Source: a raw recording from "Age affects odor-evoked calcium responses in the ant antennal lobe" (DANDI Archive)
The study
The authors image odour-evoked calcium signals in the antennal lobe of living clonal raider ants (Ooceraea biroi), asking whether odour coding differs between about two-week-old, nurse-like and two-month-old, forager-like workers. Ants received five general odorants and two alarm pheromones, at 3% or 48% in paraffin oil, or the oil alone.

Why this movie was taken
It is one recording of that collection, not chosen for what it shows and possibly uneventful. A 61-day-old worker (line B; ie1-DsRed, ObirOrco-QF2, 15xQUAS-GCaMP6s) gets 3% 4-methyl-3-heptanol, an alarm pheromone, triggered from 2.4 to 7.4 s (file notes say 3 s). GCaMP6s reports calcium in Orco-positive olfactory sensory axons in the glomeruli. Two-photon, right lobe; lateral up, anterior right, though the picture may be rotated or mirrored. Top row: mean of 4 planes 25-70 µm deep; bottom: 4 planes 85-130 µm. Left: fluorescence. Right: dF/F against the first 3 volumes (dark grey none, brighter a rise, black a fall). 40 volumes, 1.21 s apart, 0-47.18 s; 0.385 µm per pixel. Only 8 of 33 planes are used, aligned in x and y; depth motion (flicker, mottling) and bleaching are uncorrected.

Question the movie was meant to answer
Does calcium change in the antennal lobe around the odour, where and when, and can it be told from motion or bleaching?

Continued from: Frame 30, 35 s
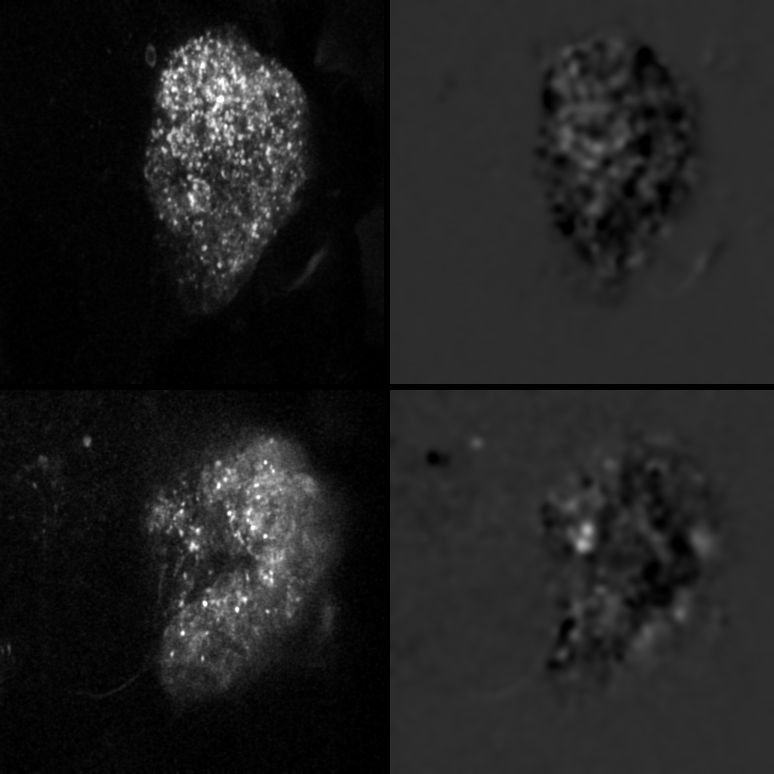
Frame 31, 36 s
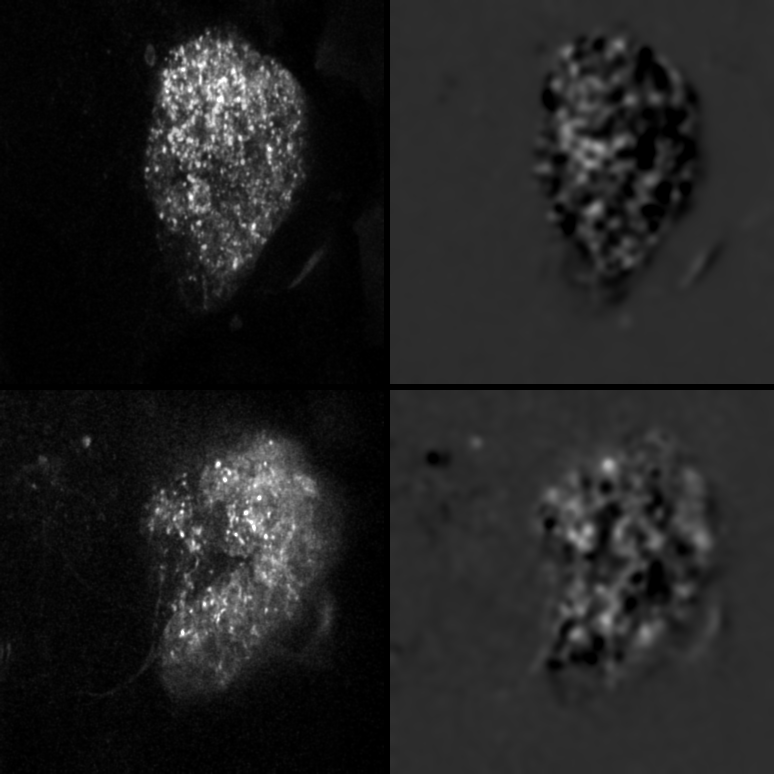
The brain makes one of its larger shifts, and the sensory axon terminals across the dim core no longer stand out clearly from the tissue around them. Their calcium has not collapsed: on average they are still about 40% above baseline, close to the 46% of the previous volume. Their two strong spots become a weaker cluster of three or so, still in place, while a new spot on the neuropil's upper margin is about as bright. That new spot sits against a dark one, as a displaced punctum would. The active terminals are therefore masked by mottling more than they are silenced.

The fibre beside the deep neuropil becomes longer and clearer, a curved strand sharpens outside the opposite edge, many deep puncta are exchanged, and mottling surges at both depths. Such a lobe-wide change within one volume fits depth motion far better than synchronous firing or inhibition.

The outer-margin rise merges into a pale band along that flank, so it is uninformative here.

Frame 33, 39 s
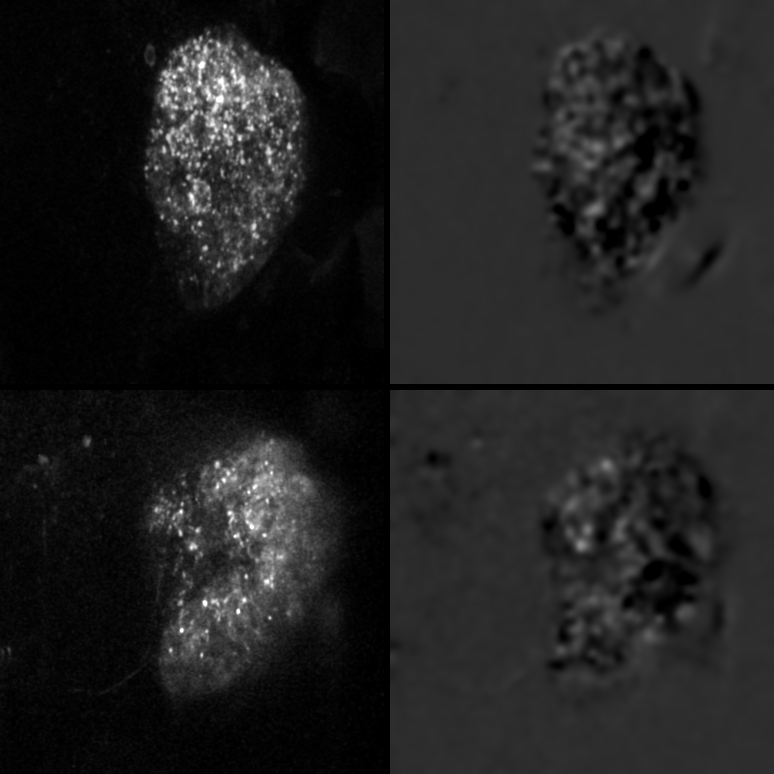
The sensory axon terminals across the dim core keep losing calcium, from about 35% above baseline at 38 s to 25% at 39 s, some 23 s after their rise began. At 38 s the brain stays close to its displaced position, and the terminals remain a small cluster among equally bright patches. By 39 s it moves again: the fibre beside the deep neuropil fades, the strand outside the superficial lobe turns from rise to fall, and much of the mottling eases. The cluster stands out again, but as a few modest spots rather than the strong pair seen at 34 s. The shift may sharpen this last step, but the level continues the decline that began after 22 s, so slower firing or calcium clearance is the likelier cause.

The upper-margin spot persists at 38 s, then fades together with its dark partner, supporting displacement. A broad fall spreads through the outer deep neuropil from 38 to 39 s, probably because dimmer tissue has entered the planes; inhibition of these axons cannot be excluded. Pale spots bordering that fall make the outer-margin sites hard to judge.

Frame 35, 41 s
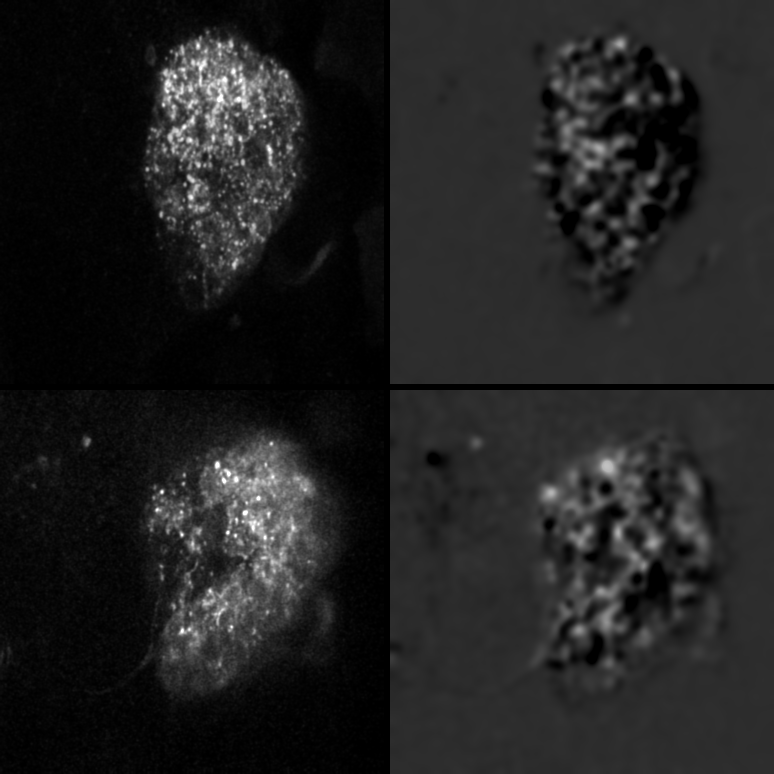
The sensory axon terminals across the dim core retain only a modest rise, about a quarter above baseline at 40 s. The lobe briefly settles: superficial mottling almost vanishes, and the rise again stands out as two touching spots. The last comparably calm volume, at 34 s, showed the same two spots at about twice this strength, so the scattered look at 39 s was partly positional but the loss of signal is real. The outer-margin rise and the smaller one farther along also reappear as compact spots, supporting modest activity at both, though slow drift remains possible. A band of falls between them eases but persists, so displacement, bleaching or lower basal calcium could contribute.

By 41 s the brain jumps back almost exactly to its displaced position of 36 s. Puncta rearrange at both depths and fine processes appear beside the core, while the main rise dissolves into mottling; it is about a quarter weaker than it was at 36 s in the same tissue. The upper-margin spot returns with its dark partner, and a second pair appears at the small cluster's edge in the same orientation, as a shared tissue shift would produce.

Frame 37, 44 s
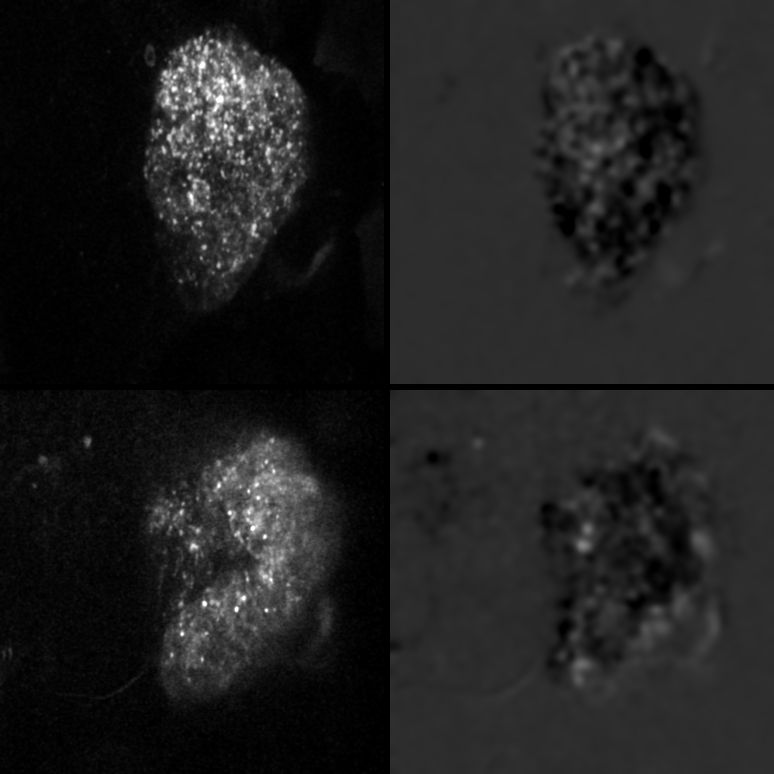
The sensory axon terminals across the dim core keep a small rise about 28 s after it began, near 28% at 42 s and 23% at 44 s, roughly a quarter of its peak. At 42 s the lobe remains close to its displaced position, so they form only a small cluster within strong mottling. By 44 s the brain has moved again, mottling eases at both depths, and the rise reappears in place as two small, touching spots. Its repeated return to the same place after large shifts, at a steadily lower level, is what a local calcium signal that is slowly dying away would give; slow drift is a weaker explanation.

The outer-margin rise is also compact again, at about 20%, while the smaller one farther along is a broader patch near a pale rim outside the neuropil, which makes it less secure. The upper-margin spot and its dark partner disappear together, as displacement predicts. Falls now cover much of the upper and outer deep neuropil and the superficial flank; depth change and bleaching probably both contribute, and reduced basal calcium remains unproven.

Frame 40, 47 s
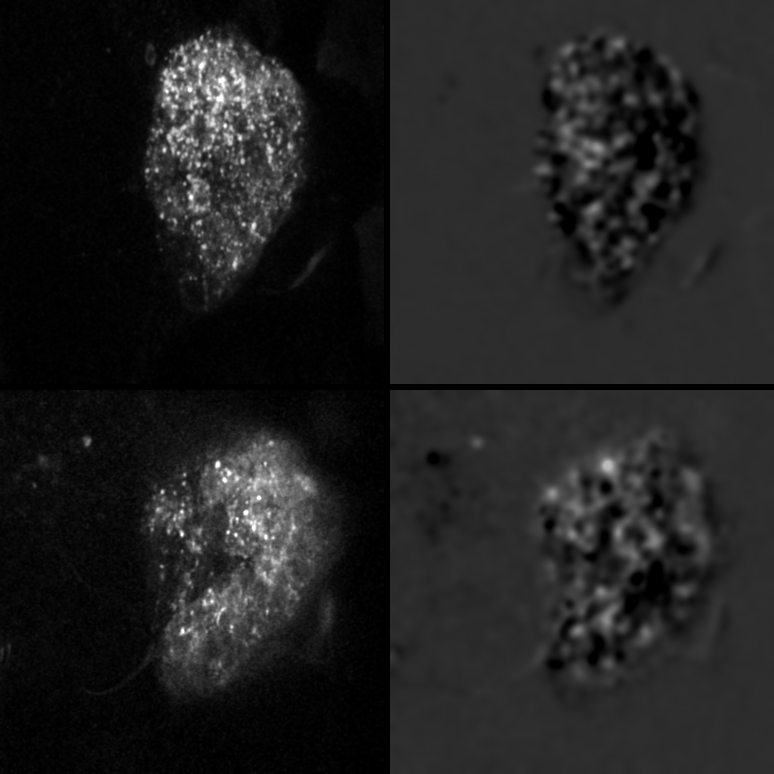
The signal of the sensory axon terminals across the dim core has nearly died away, about 30 s after it began: it lies between 15 and 20% above baseline from 45 to 47 s, against about 100% at its peak. At 45 s mottling strengthens and the two spots lie among pale patches; at 46 s the lobe returns near its 44 s position and they stand out again, slightly weaker. By 47 s the brain jumps again: puncta are exchanged, the main rise dissolves, and the paired rises and falls seen at 41 s return at the upper margin and the small cluster's edge. In this same recurring position the terminals were about 40% above baseline at 36 s, 30% at 41 s and 15% now, so the decline is not a matter of depth. The outer-margin rise has also about halved over those three volumes.

The recording ends without a clear response locked to the odour. The terminals across the core began late, rose within a few seconds and decayed over tens of seconds, as local calcium would; whether the axons fired throughout or cleared calcium slowly is open. Attributing either site to 4-methyl-3-heptanol would need repeated trials and oil controls.

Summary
In the antennal lobe, axons of Orco-positive sensory neurons sharing a receptor converge on glomeruli. Spikes let calcium into their terminals, GCaMP6s brightens, and the axons pass the message to unlabelled neurons. From 0 to 7 s, spanning the trigger, the terminals showed mainly mottling that shifted as the brain moved. A faint rise at the deep neuropil's outer margin appeared at 7–8 s, reached about a third above baseline by 11–12 s, largely held until about 30 s, and then weakened. The strongest rise began at 16 s, in a small group of puncta at the edge of the dim core. It doubled their brightness by 18–22 s, then declined steadily, halving by 33 s and falling to about 15% by 47 s. Meanwhile the brain moved repeatedly among several positions, exchanging puncta throughout the lobe. At 36, 41 and 47 s it reached a strongly displaced state in which mottling masked the main rise. Falls in dF/F were widespread and probably mix depth change with bleaching; inhibition was not demonstrated.

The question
Partly. Calcium very probably changes at one deep site at the core's edge, from 16 s, about 8 s after the trigger ended. Its puncta brighten in place while the lobe holds much the same position (15–18 s), and its decline shows whenever the same position recurs (22, 28 and 33 s; 36, 41 and 47 s), so motion does not explain it; bleaching nearby is far too small. The outer-margin rise starts as the trigger ends and is a better match in time: in other recordings of this collection, glomeruli given other odours at 48% began to brighten during the trigger or within about a second of its end and kept rising to about 11–12 s. It is weaker, though, and slow drift could contribute. The lobe-wide mottling at 36, 41 and 47 s is motion. A response to 4-methyl-3-heptanol is neither shown nor excluded, since this is one trial without an oil control and unused planes could hide one.

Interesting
1. The late rise at the core's edge climbs within about 4 s and decays over tens of seconds, with a time constant near 14 s. GCaMP6s itself releases calcium within about a second (PMC5138832), so either firing tapered or the terminals cleared calcium slowly. Spontaneous firing, lingering odour or release from inhibition could have started it. I am confident of a local calcium signal, much less of its cause. Oil-only trials, repeated odour and silenced antennae would test this.

2. The displaced state recurs at 36, 41 and 47 s with nearly matching mottling, and similar superficial mottling is already present at 25 and 30–31 s. This suggests a rhythmic push from haemolymph pumping or muscle, added to a slow drift. The recurrence is secure, but a period of about 5–6 s is tentative and could be a faster rhythm aliased by 1.21 s sampling. Fast single-plane imaging with heart and muscle recording would tell.

3. The outer-margin rise looks smooth and holds a plateau, whereas the core site is punctate and decays. Their glomeruli may differ in terminal packing and in how long their axons fire, or the smooth rise may be out-of-focus tissue. I have low confidence; high-resolution stacks of both sites would help.

